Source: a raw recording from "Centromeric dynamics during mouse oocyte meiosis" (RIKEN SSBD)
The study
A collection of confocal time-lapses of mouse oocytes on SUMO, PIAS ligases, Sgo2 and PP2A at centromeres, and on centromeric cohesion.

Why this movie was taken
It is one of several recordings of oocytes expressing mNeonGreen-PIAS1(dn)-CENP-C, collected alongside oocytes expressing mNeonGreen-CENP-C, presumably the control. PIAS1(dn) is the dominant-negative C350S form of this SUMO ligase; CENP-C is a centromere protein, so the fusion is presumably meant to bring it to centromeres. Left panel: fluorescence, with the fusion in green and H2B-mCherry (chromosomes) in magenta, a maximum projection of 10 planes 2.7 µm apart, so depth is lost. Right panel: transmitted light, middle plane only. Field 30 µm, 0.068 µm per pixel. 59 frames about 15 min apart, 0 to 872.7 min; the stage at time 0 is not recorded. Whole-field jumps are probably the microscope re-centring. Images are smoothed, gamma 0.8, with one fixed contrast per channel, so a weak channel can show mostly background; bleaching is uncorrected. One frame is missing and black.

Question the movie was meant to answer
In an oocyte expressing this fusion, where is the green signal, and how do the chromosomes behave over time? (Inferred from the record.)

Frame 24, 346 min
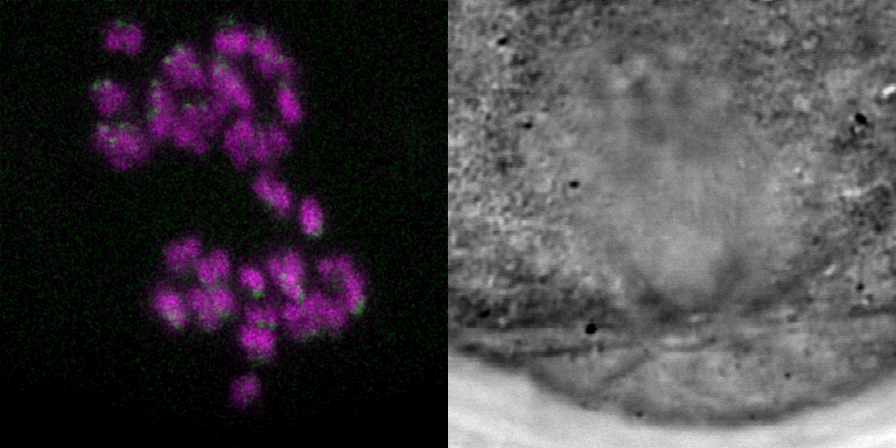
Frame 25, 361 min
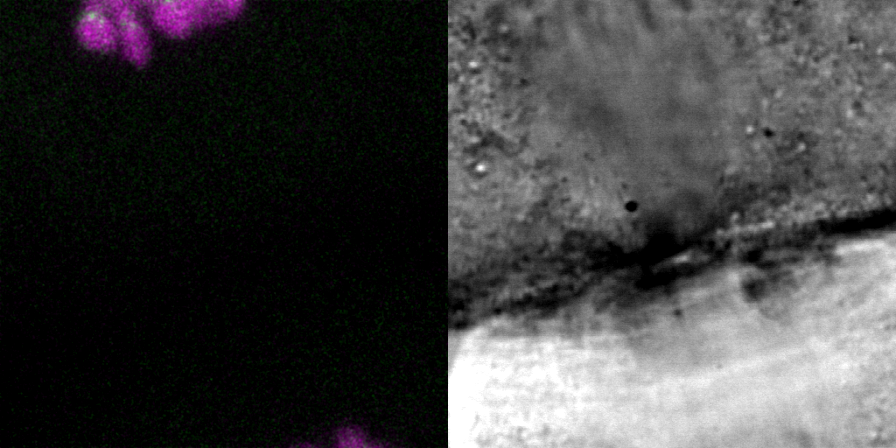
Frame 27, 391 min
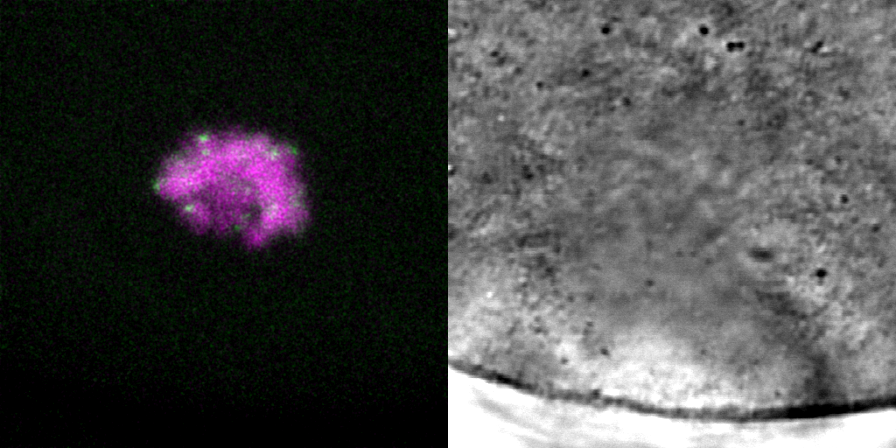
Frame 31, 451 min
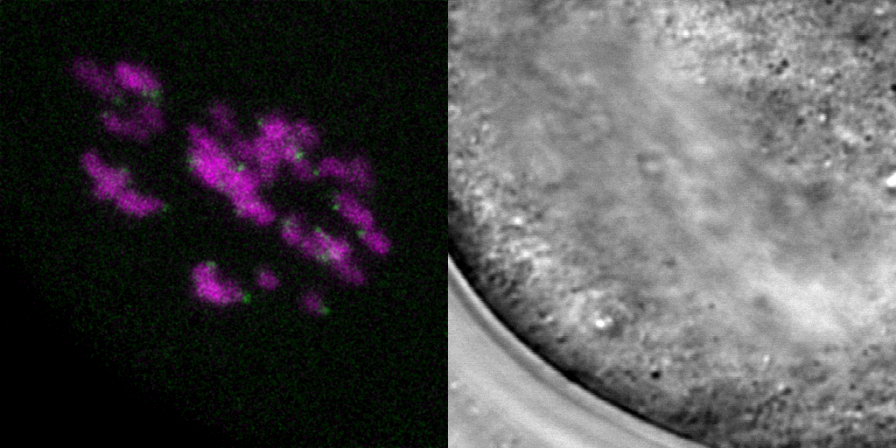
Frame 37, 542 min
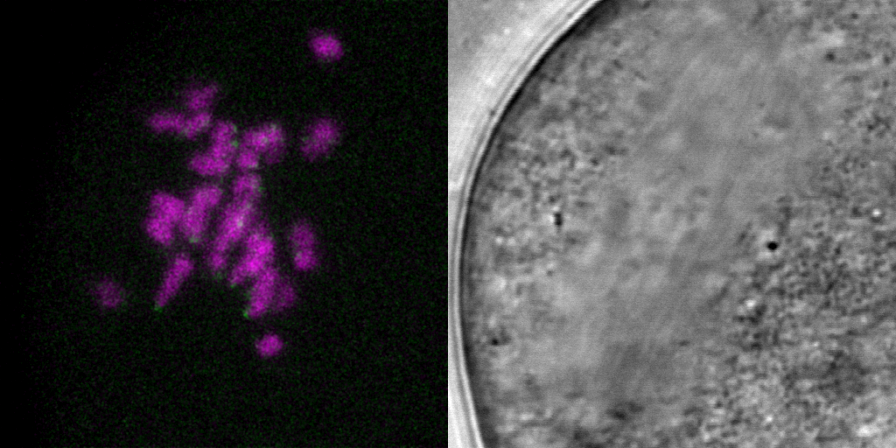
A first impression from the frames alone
Chromosomes scatter as soon as the telophase mass opens, so sister cohesion was probably already lost. Seen: the mass is still compact at 421 min, but bodies lie over 20 µm of the spindle by 451 min without first forming a plate. Several carry one mNeonGreen focus, at a poleward tip where the direction is clear, and the smallest hold far less H2B than an average dyad should. Known: dyads tied at the centromere can balance at the equator, while single chromatids cannot. Inference: the movie shows no later separation event, so centromeric cohesion probably failed at or near anaphase I and the compact mass hid it. Two control oocytes kept a plate and two other fusion oocytes scattered, which links this to PIAS1(dn). The result suggests that PIAS activity at centromeres supports Sgo2-PP2A protection, but the molecular step is not shown.

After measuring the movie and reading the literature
Sister chromatids part early without centromere SUMO ligase
In four of four filmed egg cells carrying a disabled SUMO ligase at their centromeres, the chromosomes scattered after the first division instead of lining up, and the stray pieces looked like half-chromosomes, most likely the effect that the study's authors already reported.

Untested first: no spreads, Rec8, Sgo2 or PP2A staining exists here, and the test of paired green foci failed in the control, so what follows about chromatids is inference from H2B intensity.

A mouse oocyte should keep 20 dyads, pairs of sister chromatids joined at the centromere, and hold them on a plate. This one does not. Its retained set spans 12.1 µm at 421 min, 19.4 at 436 and 23.9 at 451 min. In 29 of 29 readable frames from 436 min on, 11-58% of the H2B lies outside the main cluster. No full plate forms. Scatter is seen in 4 of 4 fusion oocytes, one by eye only, and in 0 of 1 informative control; L3 keeps a plate, while L20 never divides.

Isolated bodies hold less H2B than dyads should. Bivalents expected at 1/20 of the set read 1/17.4 to 1/18.0; isolated bodies after the scatter read 1/32.6 and 1/33.2 here and 1/39.3 in L11. Against this, L28 is intermediate (1/28.9, set cut by the edge), three bodies in L11 frames 34-35 read 1/25.4, and splitting whole sets gives only 21-29 pieces whose weighted mean does not shrink. One green focus was found on 9 of 20 bodies. The claim therefore covers the isolated bodies, not the unresolved centre. Maximum projection makes isolated bodies look larger relative to the set, which works against the reading, but it also merges bodies.

When cohesion went is less certain. Anaphase I sets look like dyad blocks, several with paired foci, and split into about 40-50 pieces, which favours loss afterwards, hidden in the telophase mass. Yet the only cleanly isolated anaphase body is chromatid-sized (1/67 of both sets). I give 0.65 to loss after anaphase onset. The reader's step to Sgo2-PP2A protection is not supported by these movies, which image neither.

This is almost certainly the study's own result. The likely source, Ding et al. 2018, is titled 'The post-anaphase SUMO pathway ensures the maintenance of centromeric cohesion through meiosis I-II transition in mammalian oocytes'. It could not be opened, so its Fig. 2A was not seen. PMC12436617, which I opened, credits it with a requirement for PIAS after anaphase I, targets unknown, and reports single chromatids at the same transition from unrestrained separase. Centromeric REC8 cleavage does likewise (PMC8629431). Nothing is left as new; interest is low.

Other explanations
(1) Failed Sgo2-PP2A protection at anaphase I onset (the first reader's reading): same meiosis II scatter; not excluded by pixels. For it: one small anaphase body (1/67). Against it: dyad-like blocks by eye, and the source's title and a citing paper place the PIAS requirement after anaphase I. About 0.2.
(2) Intact dyads scattered by a faulty meiosis II spindle or attachment: predicts bodies near 1/18-1/20. Against: 1/32.6, 1/33.2, 1/39.3. For: L28 intermediate (1/28.9), L11 frames 34-35 1/25.4, unresolved central cluster, piece counts of 21-29. About 0.1 as the main cause.
(3) Normal transient prometaphase II dispersal: predicts a plate later; none in over 400 min; L3 has no detached body. Below 0.03.
(4) CENP-C overexpression, phototoxicity or culture: only one informative control and unmatched expression. About 0.07.
(5) Drift, cropping, focus: cannot create 5-9 separate bodies in edge-free frames. Below 0.02.

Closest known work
Nearest: Ding et al. 2018 (no PMC id found, not opened), same system and same conclusion as far as title and citing text go. Nearest paper opened: PMC12436617 (passages), which credits it with that result and also shows single chromatids by metaphase II with separase S1121A; same outcome, different cause. Left as new after these: nothing.
PMC8629431 (opened, passages): cleaving centromeric REC8 before meiosis I gives single chromatids after meiosis I; centromeric REC8 protection normally lasts until late telophase I; same outcome, no SUMO.
PMC5612927 (abstract only): Mps1 inhibition removes Sgo2 and cohesin protection in meiosis I; rival mechanism.
PMC8013787 (opened, passages): deprotection at meiosis II; background.

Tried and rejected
Small-body fraction with an area cap (1/38.6, n=49): biased by the cap, replaced by a solidity filter with bivalent calibration. Blob and watershed counts as chromatid counts: cannot resolve 40 in a cluster, and the mean piece does not shrink. Isolated-body H2B at anaphase I: n=1 in main (1/67), none in L28, so no dyad calibration. Foci counts in L11: 38-50 background peaks per frame, unusable. Foci pairing: fails in control L3. Absolute H2B per isolated body in L27 (median 251, n=27): no within-movie calibration. L20 as meiosis II control: never reaches anaphase I. Projection: a maximum projection under-reports overlapping H2B, so it lowers the set total and makes isolated bodies look larger, against the chromatid reading; but it also merges bodies, and the solidity filter may favour small compact ones. Dim green and smoothing can hide a second focus. Missing frames affect L3 most.

